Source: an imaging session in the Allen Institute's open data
# The cells that take over when the picture goes away

A blank screen is meant to be the visual cortex's rest condition. In this piece of mouse cortex it was no rest. When the screen went grey, most neurons fell quiet, but about thirty switched on and stayed on for five minutes. They were so active that the population as a whole was at least as busy facing nothing as facing high-contrast stripes that filled the screen. And during the runs of those stripes, the five most active cells all fired hardest in the gaps between them.

The disappearance of a pattern set off two responses. One group of cells gave a burst that peaked in about a third of a second. A second group climbed over the next few seconds and held its level until a pattern returned. Together they made up one cell in eighteen.

## The circuit and the experiment

Layer 2/3 of primary visual cortex receives signals from the thalamus, largely by way of layer 4, and passes them to higher visual areas. Its excitatory cells typically fire rarely, each for a particular edge in a particular place. Local inhibitory cells help keep them quiet, and their influence changes with the size of a stimulus and with whether the animal is moving.

This session followed one four-month-old female mouse for an hour. A calcium indicator, GCaMP6s under Camk2a control, made her excitatory neurons brighten when they fired. Six planes between 146 and 226 micrometres deep were each imaged six times a second. Many cells appeared in more than one plane, and the 1,548 outlines came down to 1,022 distinct cells. "Firing" below is estimated from calcium. The fine axons and dendrites around each cell, the neuropil, also glow, and results that depend on how that glow is removed are flagged.

The mouse had no task. She saw drifting stripes (gratings) for two seconds at a time with one-second grey gaps, either across the full screen or in a small patch. She also saw scattered bright and dark spots (about six at a time), photographs, a repeated film and five minutes of plain grey. She ran about 62% of the time (84% on the grey), typically at 22 cm/s, so vision and running can be told apart for most stimuli.

In the usual respects this was ordinary cortex. Of all cells, 48% distinguished among the patch gratings and 36% among the full gratings. About 39% followed the film reliably. The spots revealed a receptive field, the part of the screen a cell responds to, in 14%, and these fields clustered in one small region.

## 1. Three per cent of the cells dominate a blank screen

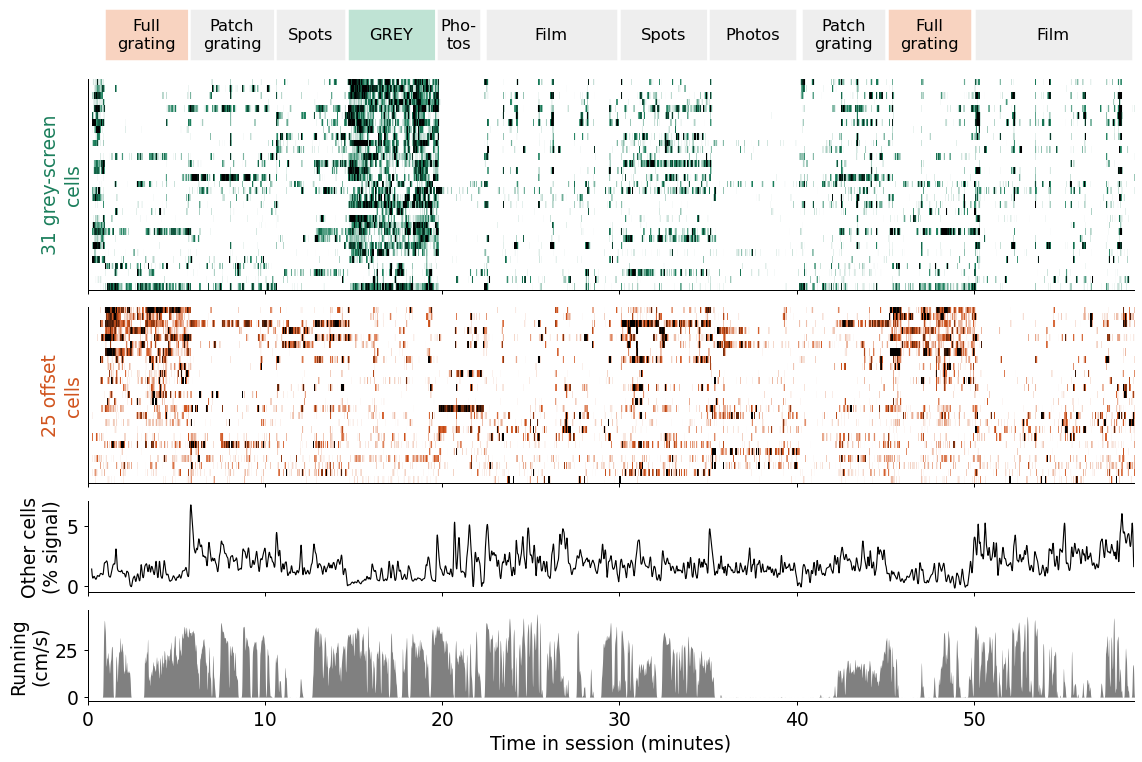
*The whole hour. Each coloured row is one cell, darker when more active. The black trace is the mean of the other 966 cells.*

During the five minutes of grey, 31 cells stayed on average more than 10% above their resting brightness, and were at least twice as active as during stimuli. I will call them grey-screen cells. They averaged 47% above rest, while the median cell sat at 0.5%. They hardly tired: in the fifth minute they kept about 85% of their first-minute level.

These 31 cells produced about 60% of the population's summed calcium signal on grey. The share falls to 45% with heavier removal of neuropil, and to a third if only brief transients count. For comparison, the 31 cells most active in one film block produced only 16% of the signal in the other. But grey was not unique: the equivalent share was about 45% for spots and 60% for full-grating blocks.

They were not simply cells that happened to be busy for those minutes. The session held 18 other blank pauses, lasting 4 to 18 seconds and scattered through the hour. The group rose in all 18, and 28 of the 31 cells rose on average. They lay in all six planes without clustering, and their immediate neighbours were about as quiet as any other cell. A local glow or a shift of focus would not behave that way.

Neurons that are suppressed by contrast have been known in the visual system since the 1960s, usually as 1–5% of cells. In mouse visual cortex, many are inhibitory cells of the VIP class, and such suppression is rare among excitatory cells (Millman and colleagues, eLife, 2020). The fraction here fits that rarity. The surprise is how much of the so-called spontaneous activity these few cells supply. They probably receive a steady excitatory drive that patterned input normally cancels.

## 2. Another group fires when a large pattern ends

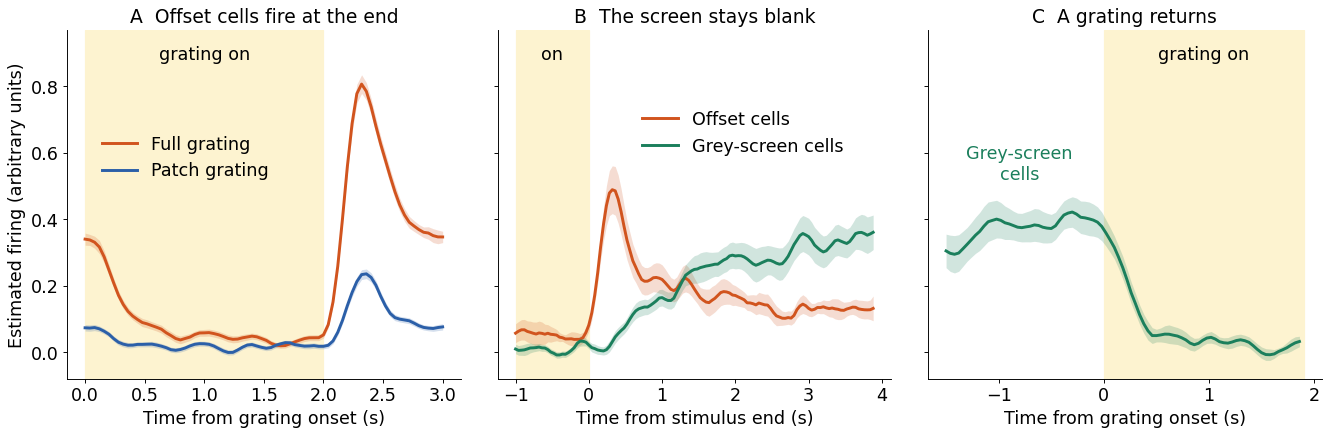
*Yellow marks a stimulus on the screen. A: offset cells around 184 gratings of each size. B: both groups in 18 longer pauses, pooled. C: grey-screen cells as a grating ends 15 of those pauses. Bands are standard errors across trials.*

Thirty-nine cells fired more in the gap after a full grating than during it, and did so in each of two blocks 44 minutes apart. Chance would give fewer than one. Fourteen were grey-screen cells beginning their climb. The other 25, which I will call offset cells, fired about eight times more in the gap than during the grating. They supplied roughly a third of the population's calcium signal in those blocks, and just seven of them gave three-quarters of the burst. The neuropil around them showed no comparable burst.

Offset cells reported a change more than a state. On the long grey screen they fired at only a tenth of their level in the gaps, whereas flickering spots kept them about two-thirds as active as full-grating blocks did. They were not keeping time with the stimulus rhythm either. The burst was there after the very first grating, and on the eight occasions when a grating was left out, no burst came at the moment it would have ended.

Only 3 of the 25 depended on the orientation of the vanished stripes, though 7 depended on their width. Size mattered more: the end of a patch drew a quarter of the response, even when only running trials are compared. These cells were picked using full gratings, which favours that result, but picking with either size raises it only to a third.

One possible mechanism is rebound from inhibition. Inhibitory cells of the somatostatin class prefer large, high-contrast gratings and are only weakly selective for orientation (Adesnik and colleagues, Nature, 2012; Millman and colleagues, 2020). A cell released from them could fire after large gratings of any orientation, as these did. No inhibitory cells were recorded here, so this is an inference from resemblance.

## 3. A fast burst is followed by a slow climb

When a pause lasted long enough, the order was clear. As a group, offset cells peaked about 0.3 seconds after the stimulus ended and then fell back. At that moment the grey-screen cells had barely started. They reached about 40% of their eventual firing late in the first second and were near their plateau by three seconds. The usual one-second gap between stimuli therefore hides most of what they do.

There was no fixed moment of handover. The pooled curves cross at 1.3 seconds, but grey-screen cells led within about half a second of a patch ending, and only drew level about two seconds after a full grating.

Switching off was much faster. A returning grating halved the grey-screen cells' firing within 0.3 seconds and then held it at about 7% of its previous level. A sluggish indicator is unlikely to explain the slow climb, because the same indicator showed the offset cells' quick rise.

Offset cells also kept an order among themselves. Their calcium signals reached half height between 0.22 and 0.86 seconds after the grating ended. Early cells in the first block were early again in the second (rank correlation 0.85). The pauses were too few to rank grey-screen cells. The slowest offset cells were as slow as the quickest grey-screen cells, so the two groups may be the ends of one continuum.

My guess is that stimulation leaves a suppression that takes seconds to wear off, through slow inhibition or adaptation earlier in the pathway.

## 4. Grey-screen cells have a receptive field in reverse

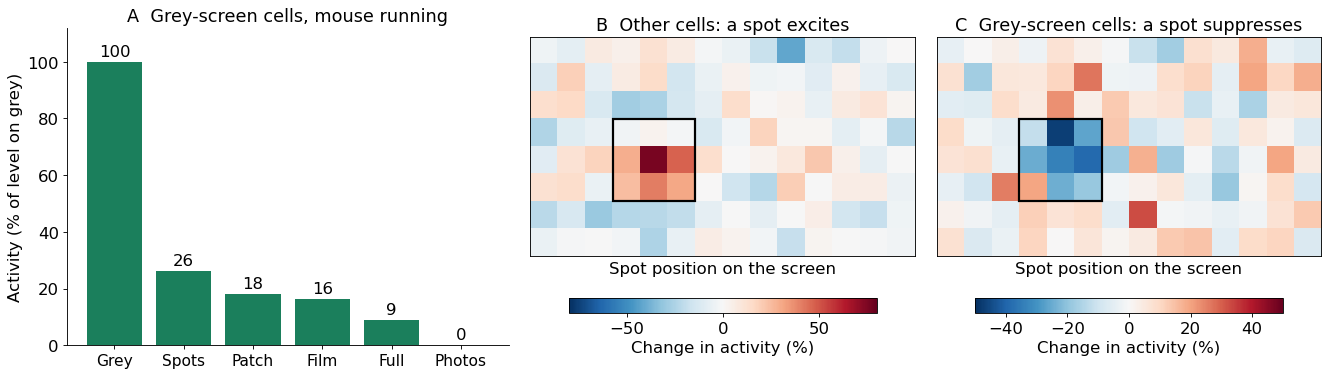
*A: mean activity of grey-screen cells in each kind of block, including any gaps, during running only. B and C: the effect of a spot at each screen position. The box marks the region where most receptive fields lay.*

Every kind of pattern held these cells down. With the mouse running throughout, they kept 26% of their grey-screen activity during spots, 18% during patch blocks, 16% during the film and 9% during full-grating blocks. Photographs, which followed one another almost without a break, all but silenced them.

The spots showed where suppression was strongest. Compared with spots elsewhere, a spot inside the region that this piece of cortex watches raised the other cells' activity by 70% (25% with the heaviest neuropil removal). The same spot lowered the grey-screen cells' activity by 36%, with 22 of the 31 cells moving in that direction, about a dozen clearly. Bright and dark spots worked equally well, at 36% and 37%. Chance produced drops of only about 12% at most, and a drop of 22% remained even with no neuropil removed.

As a group, then, these cells fire more when their own part of the visual field is empty. Overall brightness and general alertness cannot easily explain an effect that is tied to one place and is the same for black and white. Yet after more than a second without a spot in that region, they reached only about 40% of their grey-screen level, against nearly 70% that far into a true pause. Pattern farther away probably counts too.

In the film, grey-screen cells came on at the same moments in each showing, with a correlation of 0.92 between averages of alternate repeats. About 15% of the film held 61% of their activity, mostly in two stretches, one of about 4 seconds and one of about 14. The mouse ran no faster at those times, and the other cells tended to be quieter. I would predict that these scenes are locally featureless or still, but the film's frames were not available to check.

The simplest mechanism is inhibition pooled from neighbouring cells that respond to bright and to dark. The suppression could equally be inherited from the retina or thalamus.

## 5. Running strengthens the blank signal but does not create it

On the long grey screen, grey-screen cells were about 1.8 times as active when the mouse ran as when she stood still. In pauses after full gratings the ratio was 1.5. Offset bursts were 1.7 times as large. Ordinary tuned cells gained about as much: running multiplied their best responses by 1.4 for patches and 1.5 for full gratings, in line with the well-known boost from locomotion (Niell and Stryker, Neuron, 2010). For grey-screen cells, speed mattered little once she was moving. Going from below 10 cm/s to above 30 added only about a fifth.

The group was not uniform. On the long grey screen, 18 cells were at least twice as active during running, but three were more than four times as active at rest. That split rests on only 27 seconds of stillness, yet it held in the separate pauses, even among those that followed the same stimulus. A blank view was thus reported by partly different cells depending on what the animal was doing.

A cell that fires when a mouse runs and nothing moves might be signalling a mismatch between expected and actual visual motion. Whether such signals need a prediction, or only visual tuning boosted by running, is debated (Muzzu and Saleem, Cell Reports, 2021). The picture here was never tied to her running, so this session cannot decide, but running was not required. In the eight pauses when the mouse was still, 29 of the 31 grey-screen cells rose anyway. Offset bursts also occurred at rest, and their size did not depend on which way the stripes had been moving. Running seems to scale a visual signal, perhaps through arousal, which could not be measured separately because pupil size was not usable.

## 6. A small patch drives the circuit harder than a full screen

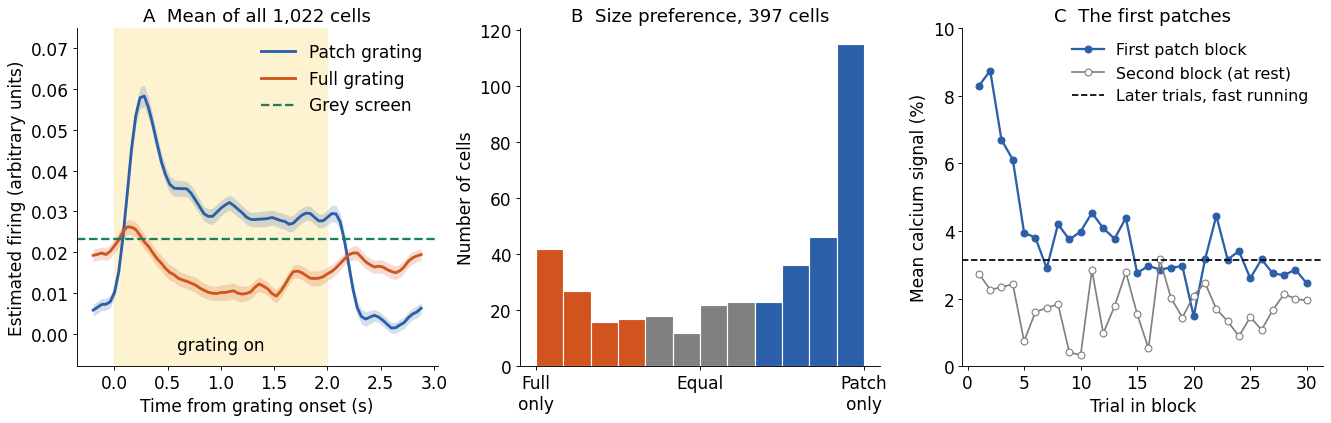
*A: mean firing of all cells, with the level on the long grey screen dashed. B: size preference, coloured where one response is at least twice the other. C: the population response to successive patches.*

Among 397 cells with a clear, tuned grating response, 220 (55%) responded at least twice as strongly to the patch as to the full screen. Another 102 (26%, or about a fifth by other criteria) did the opposite, and the rest fell in between. Cells kept their preference from the first pair of blocks to the second (rank correlation 0.77), although the order of the two sizes was reversed. Slow drift is therefore an unlikely cause.

Averaged over all cells, the patch evoked 2.4 times the activity of the full grating. That ratio is sensitive to neuropil and falls to 1.2 with the heaviest removal, whereas the counts of cells barely change. Under none of these corrections did the full grating clearly lift the population above its grey-screen level. It changed which cells were active without raising the total.

This is surround suppression, in which stimulation around a receptive field weakens the response to its centre. It is usually attributed in part to somatostatin cells, so one source of inhibition could explain both the weak response to a full grating and the burst after it. Running is known to weaken surround suppression (Ayaz and colleagues, Current Biology, 2013), but whether it did so here depended on the neuropil correction. Some of the cells preferring the full screen may simply have had receptive fields outside the patch.

## 7. The first few patches recruit extra cells

When the patch first appeared, after five minutes of full gratings, the circuit gave a far larger response than it ever gave to a patch again. The first two patches evoked 2.7 times the signal of later patches seen during fast running, or 1.7 times with the heaviest neuropil removal. They activated 139 and 154 cells, against a usual 57. Over half of these hardly responded to the same grating later, compared with one in seven on an ordinary trial, though most still answered other patches.

The surge was largely gone by the fifth patch, twelve seconds in. The mouse held a steady 33–35 cm/s throughout, so a change of speed did not cause it. The stripes changed direction on every trial, so the fading was not specific to one grating. A looped set of twelve photographs behaved similarly, with the response falling to about 30% by the fourth loop at nearly constant speed (65% with the heaviest neuropil removal).

The circuit may begin each new kind of stimulus with a broad response and then narrow it through adaptation or growing inhibition. A brief jolt of arousal would look the same. Indeed, equally large surges came later among the photographs, when the mouse set off again after a halt. The second patch block showed no such surge, but she was resting then. With one clear instance per stimulus, this is the least secure finding.

## A few unusual cells

The strongest offset cell, 210 micrometres deep, fired more after the grating than during it on 168 of 184 trials. Its burst was about 13 times larger after a full grating than after a patch. Another, at 194 micrometres, ignored size entirely and fired equally after both. A third fired 4.6 times more after broad stripes than after narrow ones, so its burst retained something of what had just been shown.

A fourth led a double life. While a full grating was on, it responded sharply to one orientation, like a textbook cortical neuron. When the grating ended, it fired whatever the orientation had been. Selective excitation riding on unselective inhibition would produce that combination within a single cell.

## What this suggests

In this one mouse, layer 2/3 gave the absence of pattern its own signal: a fast burst when a large pattern ended, then a slow, sustained and partly local report that nothing had replaced it. The cells are presumed excitatory from the genetic label, though their resemblance to VIP cells means a few mislabelled inhibitory cells cannot be excluded. It is unknown whether they form a lasting cell type, or whether their targets use what they report. For the grey-screen cells, at least, a blank was among the most effective stimuli of the hour.

